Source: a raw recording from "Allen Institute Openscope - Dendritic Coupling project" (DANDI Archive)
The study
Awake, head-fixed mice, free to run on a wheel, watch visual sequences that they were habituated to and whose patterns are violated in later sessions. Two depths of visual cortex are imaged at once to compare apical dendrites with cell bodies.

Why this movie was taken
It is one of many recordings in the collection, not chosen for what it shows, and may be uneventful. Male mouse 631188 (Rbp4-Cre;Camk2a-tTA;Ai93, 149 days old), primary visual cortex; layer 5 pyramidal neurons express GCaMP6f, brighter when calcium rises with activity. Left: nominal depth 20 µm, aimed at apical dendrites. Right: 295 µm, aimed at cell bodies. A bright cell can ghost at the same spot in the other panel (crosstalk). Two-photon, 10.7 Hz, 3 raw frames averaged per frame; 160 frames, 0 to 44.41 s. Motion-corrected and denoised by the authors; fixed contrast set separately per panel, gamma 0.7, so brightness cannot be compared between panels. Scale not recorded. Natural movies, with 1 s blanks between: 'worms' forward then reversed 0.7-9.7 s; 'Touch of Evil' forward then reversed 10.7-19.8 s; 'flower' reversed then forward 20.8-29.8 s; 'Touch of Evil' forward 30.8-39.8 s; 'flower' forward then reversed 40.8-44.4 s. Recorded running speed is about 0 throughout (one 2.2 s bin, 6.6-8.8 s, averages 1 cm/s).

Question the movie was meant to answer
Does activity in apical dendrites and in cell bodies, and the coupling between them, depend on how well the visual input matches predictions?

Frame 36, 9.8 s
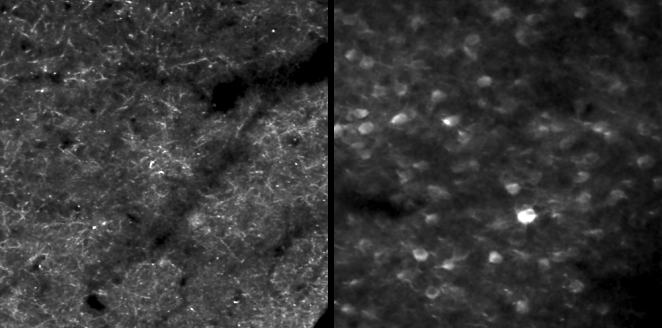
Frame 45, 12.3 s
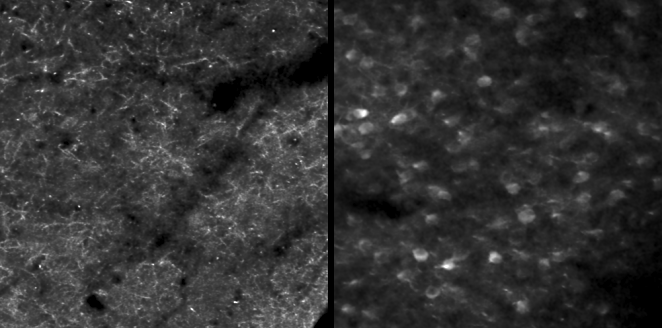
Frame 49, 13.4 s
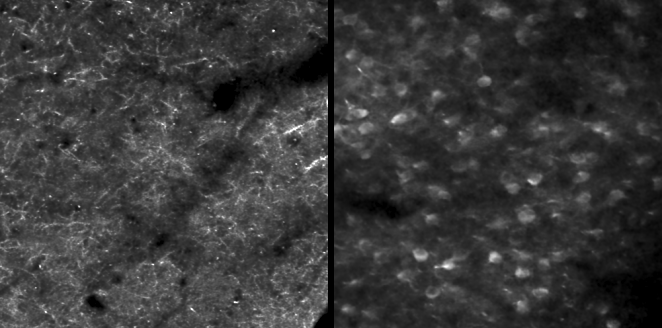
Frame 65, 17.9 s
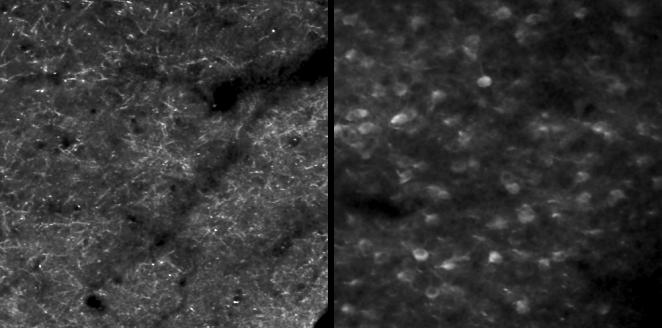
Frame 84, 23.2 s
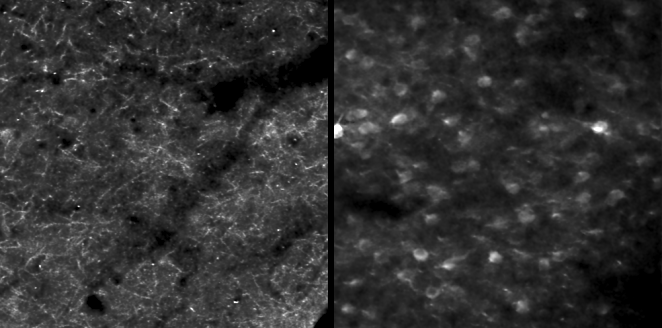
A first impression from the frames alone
A putative soma-tuft pair repeats after 32 s, only with strong bursts. The large soma saturates at 9.8 s and 41.9 s, and the same curved branch with a few distant segments lights both times. They stay dark when the soma rises less at 7.5 s. Stronger bursts are known to reach the tuft more reliably, so a threshold for invasion is a reasonable inference. This is the movie's best candidate for following one neuron in both planes.

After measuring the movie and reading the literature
Dendrite patch lights with same deep cell twice
A curved dendrite near the brain surface and two short pieces lit up only in the two moments (2 of 2) when one deep cell was brightest, 32 seconds apart, and not in its weaker flash, which suggests one neuron; the clip cannot prove that link or show a true threshold.

Two tests that the claim needs could not be run: tracing the dendrite to its cell body, and comparing tuft and soma over many unclipped events. What follows is one cell, one movie, two large events.

Layer 5 neurons send an apical dendrite to the brain surface. The first reader saw a deep cell and a surface branch light together twice and read it as one neuron whose tuft is reached only by strong bursts.

The observation holds. The cell has two very large events, at 9.8 and 41.9 s, one smaller at 7.5 s and a small re-rise at 11.2 s. A curved layer 1 branch and two short segments exceed four noise SDs around the two large events and at no other time. Chosen from the first event alone, 78% of the lit pixels re-light in the second, against at most 4.5% at 139 other times. At 7.5 s branch and segments change by 5.5 and 0.2 counts, against 107 and 133 at 9.8 s.

One neuron is likely (about 75%) but inferred. Of 108 deep sites only this one rises in both events, and 1 of 149 time shifts matches as well. Against it, a fourth re-lit piece also fires without the cell, good soma matches are common in this busy field, and a cell outside the volume is possible. In two other sessions of the mouse the cell was silent.

A threshold is not shown. The soma clips in its large events. Its crosstalk ghost in the layer 1 panel, an optical copy, is also nearly absent at 7.5 s: +5 against +43 and +90. Scaled that way, the expected tuft signal is only about 9-16 counts. The ghost is itself inconsistent, and other cells' ghosts do show at moderate rises, so this check cuts both ways. One candidate pair in another session is graded over seven events; some pairs in another mouse show tuft signal with weak soma signal.

The authors' denoising, our 3-frame averaging (0.28 s), display clipping and the 44 s excerpt could produce the dark weak event and the early start of the branch at 41.6 s, where the ghost and other dendrites also start early. They are unlikely to create the same thin branch twice. Mechanism, back-propagation or a dendritic spike, is untested.

In V1 layer 5 neurons, PMC6974354 already reports that about 40% of somatic transients, mainly small ones, are lost before the distal tuft. What is left here is one more putative example. The record poses the coupling question without answering it; no paper on this dataset was found.

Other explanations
1) Graded attenuation, indicator nonlinearity or denoiser suppression instead of a threshold (about 60% for the dark weak event). For: target ghost also missing at frame 28; a second candidate pair (rec_15983894, n=1 pair, 7 events) is graded, soma/branch steps 123/-3, 144/7, 149/7, 457/53, 460/26, 541/73, 659/140. Against: the segments stay below the ghost-scaled expectation; ghosts of two other cells do show at moderate or small soma steps (cell B: 486 gives +20; cell C: 111 gives +16), so processing does not always erase them. The ghost is also an imperfect ruler: at similar halo (174, 155, 164) it reads 41.5, 17.2 and 8.0 at frames 38, 41 and 28. 2) Another soma outside the imaged volume, co-active twice (about 20-25%): not excluded. Against: the 9.8 s event is sparse (8 L1 clusters, 6 rising deep sites). 3) Ghost of the soma: rejected for the branch, which lies about 60 px away; seen separately at (193,220). 4) Motion or brightness change: unlikely, local rings subtracted and only thin shapes change. 5) Tuft leads soma at frame 150 (branch +27.5, segments +60.6, soma +18): not supported; the ghost is early too (+9.6) and many unrelated L1 clusters also begin at 150. Segments' early fraction (about 29%) exceeds the ghost's (about 13%), so a small lead is not excluded.

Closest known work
Nearest: PMC6974354, opened in parts. Awake mouse V1 L5, soma, trunk and tuft imaged semi-simultaneously: about 40% of somatic transients do not reach the distal tuft, preferentially small ones, while almost all tuft events have somatic partners; low-frequency back-propagation below a critical frequency is proposed. Captions of Figure 3B-C and Videos 1-2 indicate this same relation; it also notes relatively large proximal events lost distally. Same: area, cell class, amplitude dependence. Differs: sparse labelling, z-stack-identified neurons, many events, mostly GCaMP6s. Left as new here: only one more putative example in densely labelled tissue. It reports that Beaulieu-Laroche et al. 2019 (not opened) found more symmetric coupling (83.9% of dendritic and 73.4% of somatic events paired). PMC10860604 (opened in parts) and PMC10192216 (opened in parts): earlier separate-compartment data from the related project.

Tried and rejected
Same pair in two other sessions: soma silent, no test. Threshold from the unclipped halo (39% at frame 28): undermined by the ghost. Tuft-before-soma onset: undermined by the ghost and by other clusters starting at 150. Masks chosen on both events were circular; replaced by single-event selection. Reverse selection (events 151-152 alone) is uninformative at pixel level: 10% re-lit, exceeded elsewhere. Segment (32,259) rejected: fires without the soma. Independence estimate in a check (314 pixels against 10.5) ignores spatial clustering, so not used as a test. Pair search in other mice is not counted as replication: some pairs there show tuft signal at weak soma steps (soma 14 or 30 gives 60 to 151), against a general strong-only rule. First registration script failed, rerun in a check.

